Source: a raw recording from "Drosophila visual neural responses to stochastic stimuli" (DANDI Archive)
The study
The authors alter ion channel expression in single cell types of the fly's motion-detection circuit and ask how the timing of excitatory and inhibitory inputs sets speed tuning. T4 cells (light edges) and T5 cells (dark edges) are direction-selective.

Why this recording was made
It is one of many. Going by its label, T4T5_GC6f_SloRNAi, this female is a genetic control: slo RNAi transgene (slowpoke potassium channel) with no target cell type. The optic lobe of the living fly was imaged by two-photon (930 nm). T4 and T5 express GCaMP6f, brighter as calcium rises. Left: fluorescence, fixed contrast. Right: dF/F against each pixel's 25th percentile in this clip, -30.9% (black) to +271.4% (white), dim pixels damped. The clip covers 0 to 59.69 s, 195 frames, each averaging 4 raw frames (about 0.31 s) at a stated 13 Hz; the series header says 3 Hz, taken to be an error. It is the first 780 of 12762 raw frames. The session used visual stimuli, but what was shown in this clip and when is not stored. Scale is not recorded; the view may be rotated or mirrored. Stored frames appear already motion-corrected, so black margins and jumps can occur; bleaching is uncorrected. Horizontal stripes or uniform flicker are probably stray stimulus light. The clip was not chosen for its content and may be uneventful.
Question: where and when, if at all, does T4/T5 fluorescence change during this minute, and which changes could instead be movement or stray light?

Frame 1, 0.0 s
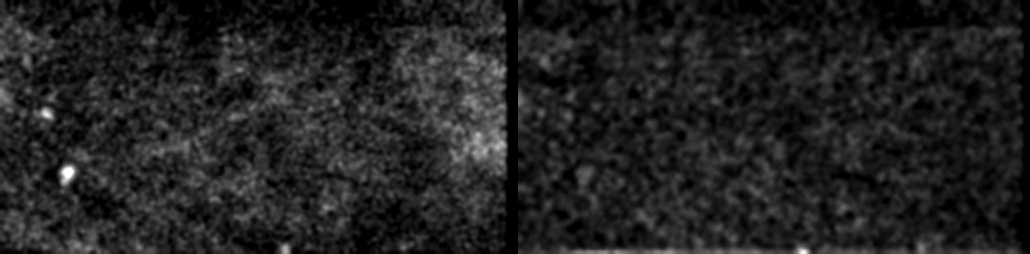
T4 and T5 neurons are the first direction-selective cells of the fly's motion pathway. From other work, T4 dendrites in the medulla compare excitatory and inhibitory inputs from neighbouring points in visual space and respond to moving light edges. T5 dendrites do the same for dark edges in the lobula. Both send axons to the lobula plate, into four layers, each for one direction of motion. Input in the preferred direction depolarises the cell, calcium enters, and GCaMP6f brightens. The wider study alters channels such as Slowpoke, a calcium- and voltage-gated potassium channel that helps repolarise neurons, to test how input timing sets speed tuning. In this control the RNAi has no driver, so Slowpoke should be intact.

At the start, the T4/T5 processes look close to their resting calcium level: GCaMP6f is dim and grainy across the neuropil, and dF/F shows no coherent band or cluster of active terminals. One flank is brighter at baseline, probably from denser labelled processes, but hardly stands out in dF/F. Two compact bright spots on the opposite side could be somata, thick neurites or autofluorescent material; their weak dF/F argues against a strong response now. The bright strip along one border is probably a motion-correction edge, not calcium. Layers cannot be assigned from this frame.

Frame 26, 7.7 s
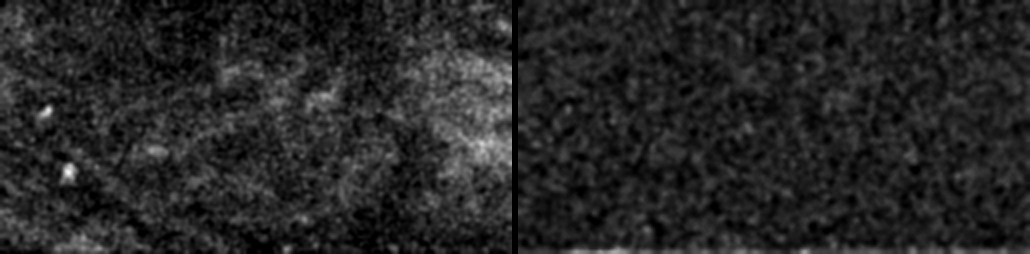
T4/T5 processes probably have two brief calcium rises in the first four seconds, then recover. At 0.6–0.9 s the end of a central branch nearest the dense flank, with a short side twig, more than doubles in GCaMP6f brightness, while a point nearer the compact spots and several diffuse patches also light up; most have faded by 1.8 s. A few neurites depolarising together could do this, for instance as imaging or the display begins. The image margin is still shifting in these frames, so movement may add to it, but the compact branch shape is hard to make by shift alone.

The second rise is at the neuropil edge, opposite the dense flank. A patch beside the smaller compact spot brightens by 2.5 s, and a second patch, in the corner beyond the larger spot, peaks at 3.1–3.4 s; both are near baseline by about 5 s. The margin has settled by 3.1 s while the corner is still bright, so tissue sliding into view does not explain all of it. The local pattern argues against uniform stray light.

The larger compact spot is already at its brightest at the start and stays so until about 7 s, so its early positive dF/F is not a response. By 7.7 s calcium is again near rest.

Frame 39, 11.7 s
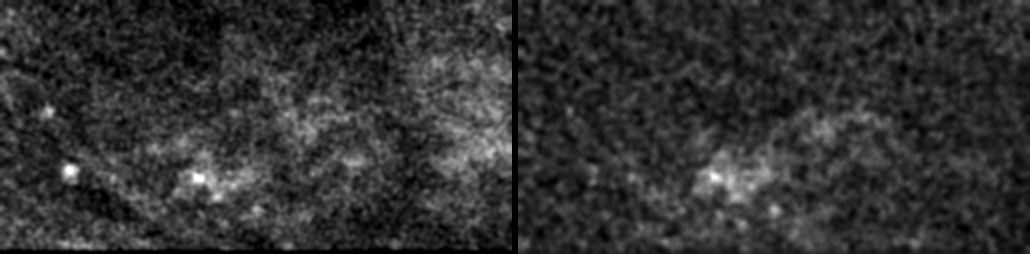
A group of T4/T5 processes now shows a clear calcium rise, probably because visual input depolarises many neighbouring cells together. The neuropil is close to rest until 11.1 s, apart from a weak corner rise beyond the larger compact spot at 9.2–9.8 s and a faint point toward the dense flank at 10.5–10.8 s. At 11.4 s a small cluster brightens near the deep border of the neuropil, roughly midway between the spots and the flank. By 11.7 s that cluster is fading and a stronger one has appeared on the side toward the compact spots, with a weaker arched band running toward the flank. Activity is therefore already travelling, as it would if an edge crossed a retinotopic array of columns, although layers cannot be assigned.

A second, different change runs underneath. From about 8 s the whole field brightens slowly, by a similar absolute amount in dark tissue and in the densely labelled flank. An increase that ignores how much indicator is present is probably stray light from a brightening screen, and it suggests that luminance is rising as these cells become active.

The clustered rise takes no more than about 0.6 s, compatible with calcium entry. The compact spots barely move, so displacement alone is unlikely. The flank shows only the field-wide increase.

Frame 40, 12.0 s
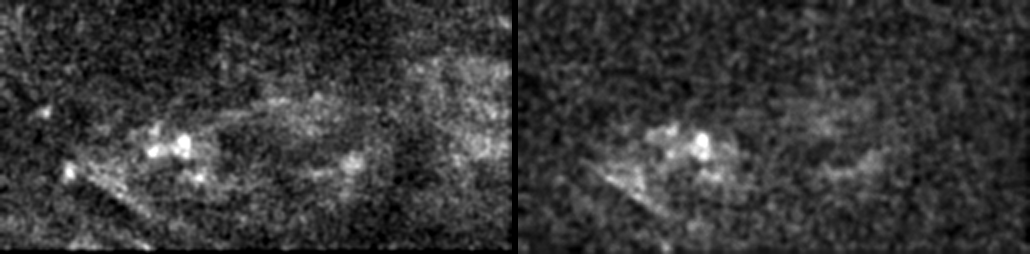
The T4/T5 calcium signal grows and shifts within about 0.3 s, probably as depolarisation reaches neighbouring processes. The point that was brightest at 11.7 s stays in place but weakens, while stronger GCaMP6f points appear beside it and toward the compact spots. Because the original point has not moved, simple sideways displacement does not explain the new peaks. A moving edge crossing adjacent columns, or recruitment of another directional layer, could produce this order, but the stimulus is unknown.

Nearer the dense flank, the arched band becomes more diffuse and a separate short arc brightens below it. The flank itself rises only by about a tenth, along with unlabelled-looking dark tissue, so it shares the slow field-wide brightening but not the local response.

A thin, straight line also brightens along the neuropil edge, running deeper from beside the larger compact spot. It probably consists of active neurites next in the path of the sweep. The larger spot looks elongated at the same moment, so a small focus shift could add to the line.

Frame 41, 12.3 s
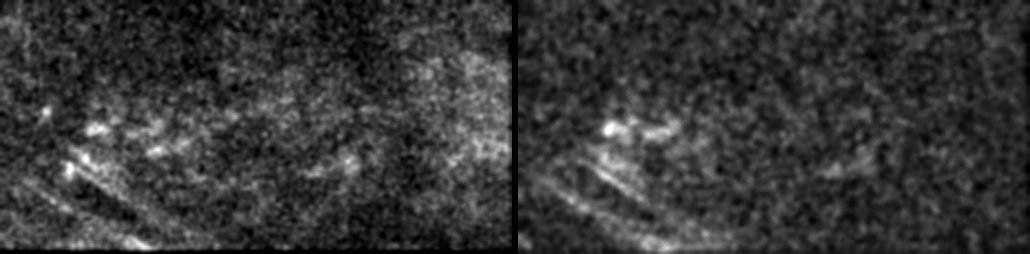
The T4/T5 calcium rise moves on toward the neuropil edge near the compact spots, while the processes that led it recover. The strongest GCaMP6f point at 12.0 s has fallen to about 40% of its peak dF/F, a neighbouring patch persists, and a new peak appears beyond it, where there was little signal before. With 11.4–12.0 s, this suggests a wave of depolarisation crossing adjacent columns, as a moving edge could cause, although the stimulus is unknown. A fall of this size in 0.3 s is plausible for GCaMP6f after a brief input.

Toward the dense flank, the arched band fades and the short arc weakens; the flank itself shows no local response.

The thin line at the edge stays in place and remains bright near the larger compact spot, and a second, roughly parallel line appears outside it. Inner line first, outer line second is the order expected if thin processes or layers join the advancing response one after another. The compact spots hardly move sideways, so simple drift is unlikely; a focus shift sweeping across slanted tissue could imitate such an order but is not needed to explain it.

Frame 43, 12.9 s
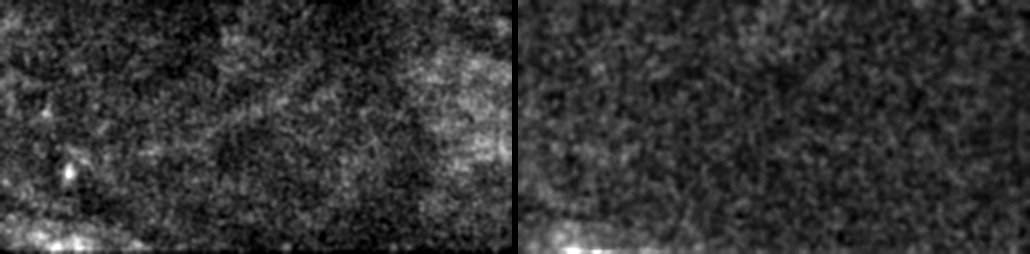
The T4/T5 activity crosses the last visible processes near the compact spots and leaves the main neuropil within about 0.6 s. At 12.6 s the deeper GCaMP6f patches and the short arc near the dense flank are fading, and the inner line survives only as a short piece beside the larger compact spot. The outer line strengthens at that moment, then disappears by 12.9 s, leaving a signal at the nearby image border.

This outward order fits depolarisation crossing successive columns or layers, followed by calcium clearance. The quick loss of the sharp lines does not argue against it: sites in this sweep keep about half of their peak dF/F one 0.3 s frame later and little after two. GCaMP6f transients in heart cells decay in about 0.13–0.17 s (PMC4630588), so such falls are within the indicator's reach, although fly neurites need not behave the same way.

The small compact spot is distorted at 12.6 s, so slight movement occurs. However, the spots keep their places and the flank keeps its usual fine texture, so a focus shift is at most a contributor. The border signal continues the same path and is probably active processes as well. The dense flank shows no local response.

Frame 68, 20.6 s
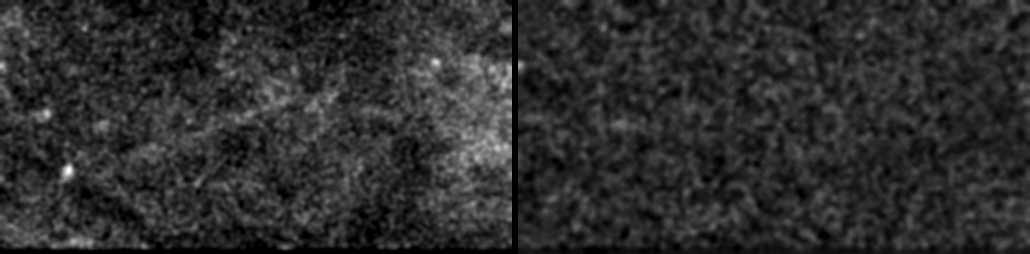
The T4/T5 sweep does not end at the border: within 0.3 s a further group responds strongly. At 13.2–13.5 s a branched cluster near the image edge beyond the smaller compact spot, with a streak beside it, more than triples in GCaMP6f brightness, then falls by half at 13.8 s and is gone by 14.2 s. This is as bright as the peak at 12.0 s. The spots hold position and the fall has the same pace as earlier sites, so depolarisation of another set of columns, or of another part of the map, is likelier than movement.

Calcium then stays close to rest, but the whole field remains brighter than at 3–8 s. The increase is similar in dark and labelled tissue, so it is probably screen light rather than sustained calcium; the image begins to darken again toward 20 s.

The central branches become brighter and sharper from about 18.2 s. A localised dF/F patch is clearest at 18.5–19.1 s, less than a doubling, and fades by 20.6 s. Weak depolarisation of a few neurites could cause this. These branches also change outline from frame to frame, so a small focus shift is possible. The dense flank and compact spots give no sustained response.

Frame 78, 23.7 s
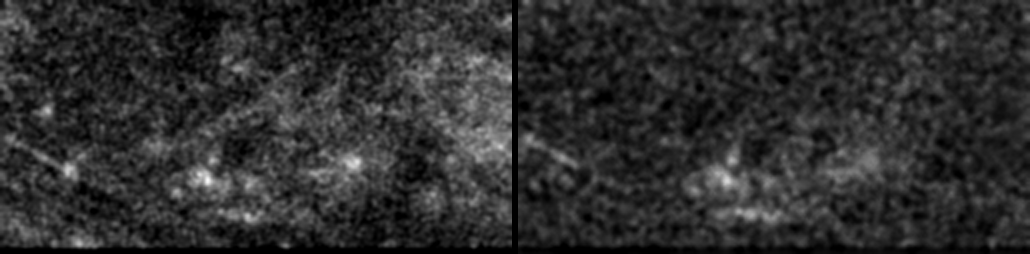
T4/T5 processes show two calcium rises here. The first is confined to the central branches: the branch end nearer the dense flank is at rest at 21.8 s, nearly triples in brightness at 22.2 s with a short side twig, then halves by 22.5 s and is almost gone by 23.1 s. The same end lit up at 0.6–0.9 s. Because the branches stay recognisable in place and the fade is plausible for GCaMP6f, a brief depolarisation of one or a few neurites is likelier than movement.

The second rise is the start of a new sweep. At 23.4 s a broad patch close to the dense flank leads alone. By 23.7 s it is weaker, and a cluster deeper in the neuropil and a short streak beside it are bright, in the same place as the 11.7 s cluster. Activity is therefore moving away from the flank, as in the first sweep and about 12 s after it, so repeated visual drive is likely although stimulus times are unknown. The whole field has been dimming since about 20 s, so this time the screen may be darkening, which would favour T5 over T4.

A thin line also appears, joining the larger compact spot to the image edge. It lies on the other side of the spot from the 12.0 s line, so it is a different process. The flank shows no local response.

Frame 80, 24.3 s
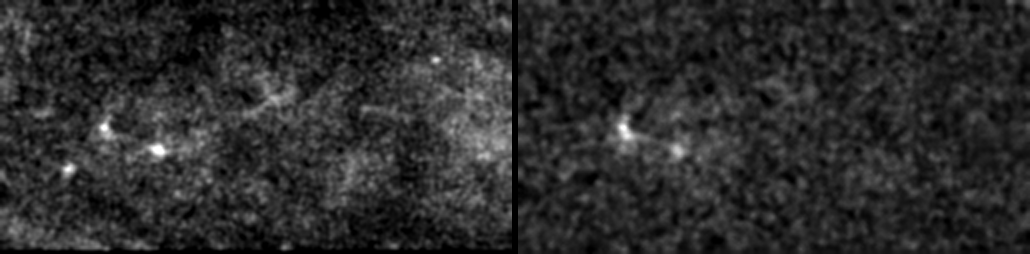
The T4/T5 activity again travels toward the neuropil edge near the compact spots, probably because neighbouring columns are depolarised in turn. The patch near the flank led at 23.4 s and the deeper cluster followed at 23.7 s. By 24.0 s the cluster has weakened to a forked remnant, while a very strong GCaMP6f point appears on its edge-facing side. By 24.3 s that point has dimmed without moving, and the peak lies still closer to the edge, joined to it by a faint thin process. The two points could belong to one neurite or to adjacent cells.

The dimming in place is plausible for calcium clearance after brief input, and the direction matches the sweep about 12 s earlier. Repetition along the same path is hard to obtain from random focus shifts, so it strengthens the reading of a visually driven wave, although a repeated movement could also recur.

The thin line between the larger compact spot and the image edge fades by 24.3 s as the central branches sharpen, so a small focus change may act there. The patch toward the flank has faded; a new sharp point at the flank lacks clear dF/F support.

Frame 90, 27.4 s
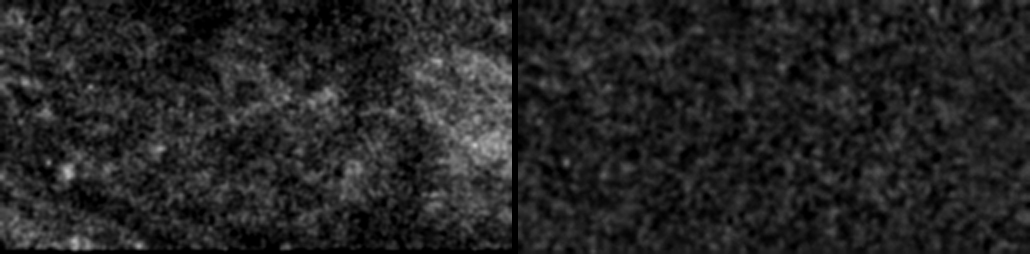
The T4/T5 sweep runs out past the compact spots, and calcium then returns close to rest. By 24.9 s the strongest process has only a faint remnant in the same place, and the deeper point has no clear dF/F left; this loss in place fits calcium clearance. A weak, diffuse patch between these points and the central branches fades by 25.2 s, perhaps a late, weakly driven group.

The response reappears farther along. At 25.5 s several small sites and short streaks brighten near the image edge beyond the smaller compact spot, close to where the first sweep ended. One point there stays more than double its baseline at 25.5–26.2 s and fades at 26.5 s. Persistence over three frames with the spots in place argues for active processes rather than a momentary focus change.

The dense flank gives a first candidate response: a small patch in its deeper part rises weakly at 24.9–25.2 s and is gone by about 25.8 s. It is brief and close to noise, so a few weakly driven neurites and a focus change are both possible.

Meanwhile the whole field continues its slow dimming, alike in dark and labelled tissue, so this is probably falling screen light and not loss of calcium. No strong local activity follows 26.5 s.

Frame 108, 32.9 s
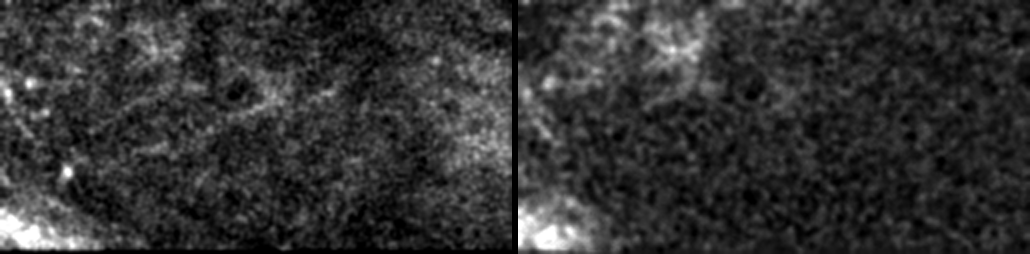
After about five quiet seconds, a third T4/T5 sweep begins at the end where the first two finished. Apart from a faint patch near the dense flank around 30.2 s, processes stay near resting calcium until 32.3 s. At 32.6 s a streak near the image edge beside the smaller compact spot nearly triples in GCaMP6f brightness. By 32.9 s a branched cluster lights up farther along that border, and an even stronger signal fills the corner beyond the larger compact spot. Visually driven depolarisation of neighbouring processes is probable; these are regions that also responded at 12.9–13.5 s.

The field-wide light level, falling since about 20 s, is lowest near 31 s and turns up from about 32.5 s. As before the first sweep, a brightening screen may be driving T4 cells, but the stimulus is not recorded.

Movement is a smaller concern than the signal suggests. The image margin shifts at 32.0 s but has returned by 32.3 s, before the rise, and the larger compact spot keeps its position. The central branches sharpen and a dark round gap appears beside them at 32.9 s, so the plane may have changed slightly. The flank does not dim, and the local pattern is not uniform stray light.

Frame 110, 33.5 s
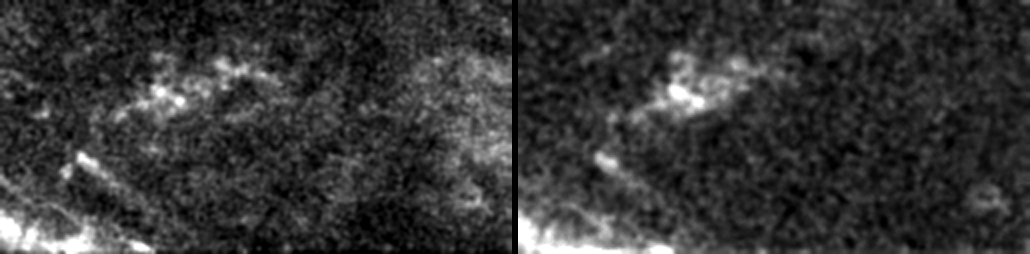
A group of T4/T5 processes is now strongly active, and activity is moving inward from the image edge. The diffuse branched cluster of 32.9 s sharpens by 33.2 s into several very bright GCaMP6f patches. By 33.5 s the outermost patch has largely faded, while two deeper points stay bright in a band reaching toward the central branches. This local rise and uneven fall fits depolarisation of different neighbouring cells or branches in turn, probably by visual motion. The patches change shape as they change brightness, so not every new peak need be a new response.

The thin processes near the compact spots join in the reverse of their 12.0–12.6 s order: the outer lines are bright at 33.2 s and the inner line lights beside the larger spot at 33.5 s. The same structures taking part in opposite order favours driven neurites over a recurring plane shift. The corner signal spreads along the border at the same time.

Some focus change is likely, because the dark round gap and the sharp central branches disappear. The field as a whole has also brightened, probably with the screen. In the dense flank only a small, weak ring appears, possibly a cell body with an unlabelled nucleus.

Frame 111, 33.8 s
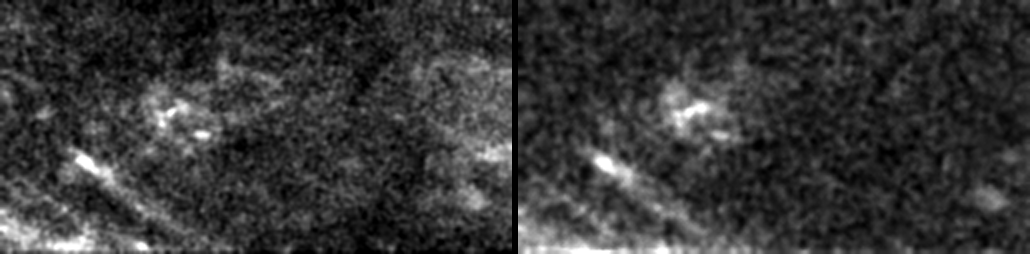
The active group of T4/T5 processes shrinks and shifts deeper, probably because the first neurites are recovering while their neighbours are still driven. The strongest GCaMP6f point at 33.5 s has fallen to a diffuse glow. Its neighbour now lies close to the end of a bright forked process, and a separate short patch appears farther in, where there was little signal. This fits depolarisation passing between adjacent processes, but the forked outline is new, so some of it may be tissue moving into the plane.

The inner thin line thickens, lengthens and reaches its peak beside the larger compact spot as the corner signal drops to about half. Corner first, outer lines next and inner line last continues the inward path, so handover between active processes explains these opposite changes without a plane shift, though one is not excluded.

In the deeper part of the dense flank, the weak ring becomes a filled patch. Either the plane moved from the middle of a cell body toward its cap, or calcium is rising in the body itself: this part of the flank has brightened over about a second, more than the field-wide light. Somata would be expected to change more slowly than fine neurites.

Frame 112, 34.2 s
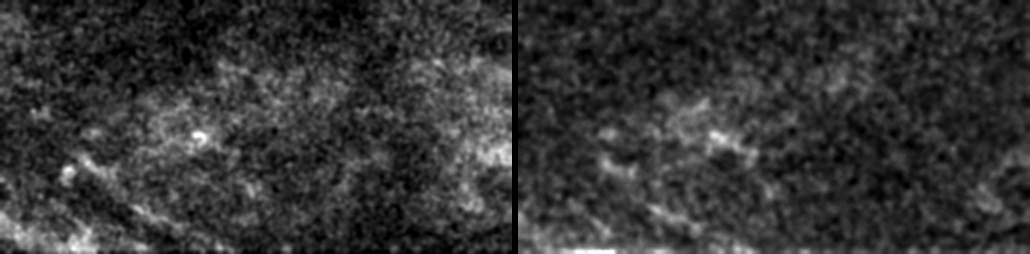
The T4/T5 activity continues to move deeper while the neurites that led it fall back, probably as calcium clears from them and neighbouring processes stay driven. The bright forked process of 33.8 s is reduced to a diffuse glow. The short patch that had appeared farther in remains bright and now extends as a streak still farther from the neuropil edge. This inward order runs opposite to the sweeps at 11.4–12.9 and 23.4–24.6 s, so a different motion direction or set of cells is probably involved, but the stimulus is unknown.

The inner thin line falls to less than half of its peak within one frame and breaks into weak fragments. Other sites in these sweeps also lose about half of their signal per frame, so calcium clearance and GCaMP6f decay suffice here. The larger compact spot becomes distinct beside it, as it would once its bright neighbour fades. The central branches blur, so the fork's loss may still be partly focus.

The filled patch in the dense flank becomes irregular, but that part of the flank stays brighter than at 32.6 s. A faint, diffuse dF/F patch toward the flank is too weak to call a response.

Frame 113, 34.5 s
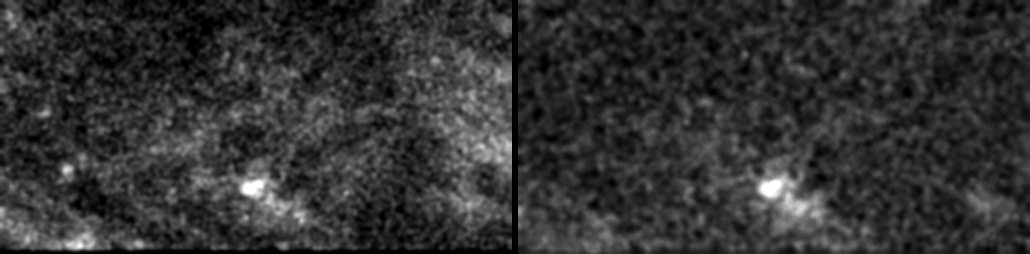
A new focus of T4/T5 activity takes over farther from the compact spots and a step nearer the dense flank, while the previously active processes return close to baseline. GCaMP6f rises to more than triple its baseline where only a weak point stood at 34.2 s, and a weaker, patchy tail extends beyond it. Growth at the same place, with the larger compact spot holding its position, argues that this is not the old streak pushed sideways. Strong depolarisation of a terminal or a small cluster of neurites, next in a sequence of neighbouring columns, is probable.

This site gave at most weak signals in the two earlier sweeps, whereas the deep cluster that led at 11.7 s and recurred at 23.7 s has stayed weak in this one. Neighbouring processes that prefer opposite paths would fit cells with opposite preferred directions, though a slightly different plane could also change which ones are seen.

The handover is abrupt: the streak and the last fragments of the thin line go within about 0.3 s. That is fast but close to the decay of other sites here, and the image margin moves only slightly, so a change of plane may have sharpened the handover without creating it. The flank keeps only a weak dF/F patch.

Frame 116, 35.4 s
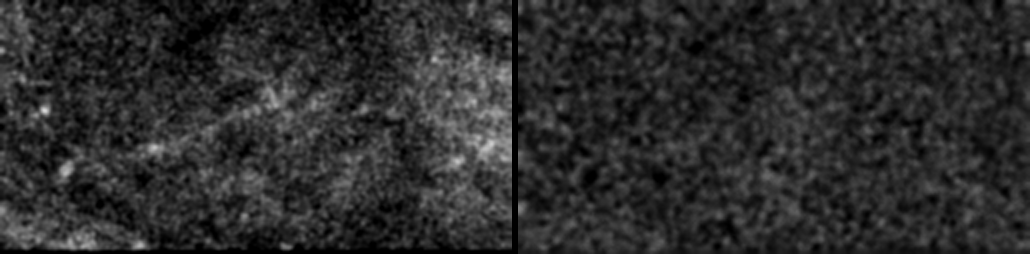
The T4/T5 activity takes a last step toward the dense flank, then ends, probably because the input has moved past these cells or stopped. By 34.8 s the strongest process of 34.5 s has dropped to a diffuse glow, while its weak tail brightens in place into two GCaMP6f points. Because the tail was already active, its rise supports sequential recruitment of neighbouring processes. The series since 32.6 s therefore runs from the image edge beyond the compact spots toward the flank, opposite to the two earlier sweeps.

A faint arc nearer the flank appears at 34.8 s and is clearest at 35.1 s. It lies where the second sweep began at 23.4 s, so this sweep ends near the other's starting point. The two points leave a dim remnant in place at 35.1 s, and by 35.4 s local calcium signals are near rest.

The field stays brighter than before 32 s, in dark and labelled tissue alike, probably with the screen. The deeper part of the dense flank fades more slowly than the neurites, as somata might. The central branches sharpen at 35.1–35.4 s with little dF/F, so a small plane change may have added to the abrupt fall.

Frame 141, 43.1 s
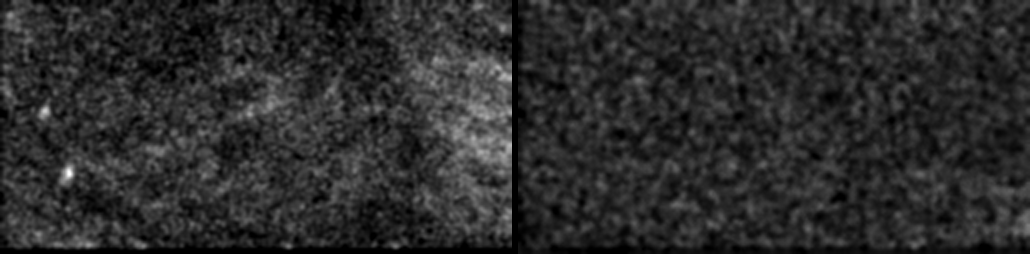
T4/T5 calcium stays near rest through most of these eight seconds, and no sweep appears in either direction. The one clear local change is at 38.5–39.1 s: the end of the central branch nearer the dense flank brightens, reaching about double its baseline at 38.8 s, and fades by 39.4 s. It is the branch end that lit up at 0.6–0.9 and 22.2 s, weaker this time, so brief depolarisation of one or a few neurites is probable. It falls between sweeps, so it may be a spontaneous event or answer a different input.

The field-wide light remains high throughout, alike in dark and labelled tissue, which suggests a steadily bright screen with little motion for these cells. The three sweeps crossed the middle of the neuropil at about 11.7, 23.7 and 34.5 s, roughly every 11–12 s, so a regular stimulus series is possible.

Single sharp points near the flank at 36.6 s and beside the central branches at 39.4 s each last one frame and may be detector noise. A faint dF/F patch between the central branches and flank at 40.6 s does not persist, and a weak one at the flank's outer border at 43.1 s is too near the margin to call a response. Both compact spots change shape while holding position, probably through small focus shifts.

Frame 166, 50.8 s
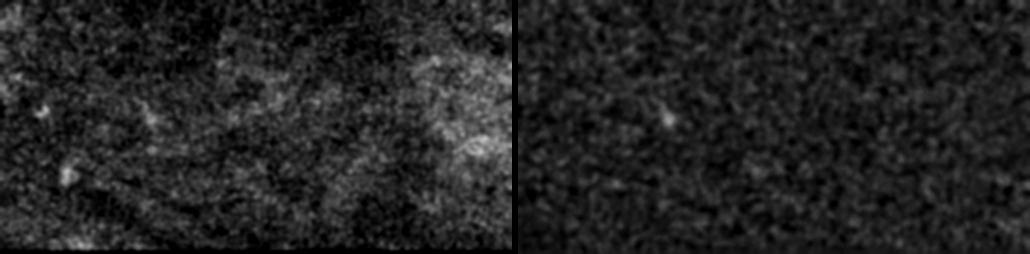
A fourth T4/T5 sweep crosses the field toward the dense flank, probably because visual input depolarises neighbouring cells in turn. It starts weakly at 44.6–45.8 s, as faint patches beyond the smaller compact spot that shift along that border away from the spots. At 46.5 s the central branches and a band beside them are strongly active, with the brightest point at the branch end nearer the flank. At 46.8 s a mottled GCaMP6f cluster fills the neuropil between these branches and the flank, and a separate patch lies beyond the branches. At 47.1 s activity is concentrated close to the flank, at the site that led the second sweep. It halves by 47.4 s and is mostly gone by 48.0 s. The direction matches the third sweep, about 12 s earlier.

The field-wide light has been falling since about 45 s, as it did around the second sweep, so a darkening screen and T5 activity are possible. The flank shows no local response of this strength.

The larger compact spot distorts and faint lines reappear beside it at 46.8 s, so a small focus shift may contribute. The strongest site stays faintly visible through 49.5 s.

At 50.8 s one small point with a short stalk about doubles between the compact spots and central branches. It may be a single active neurite, or a passing focus change.

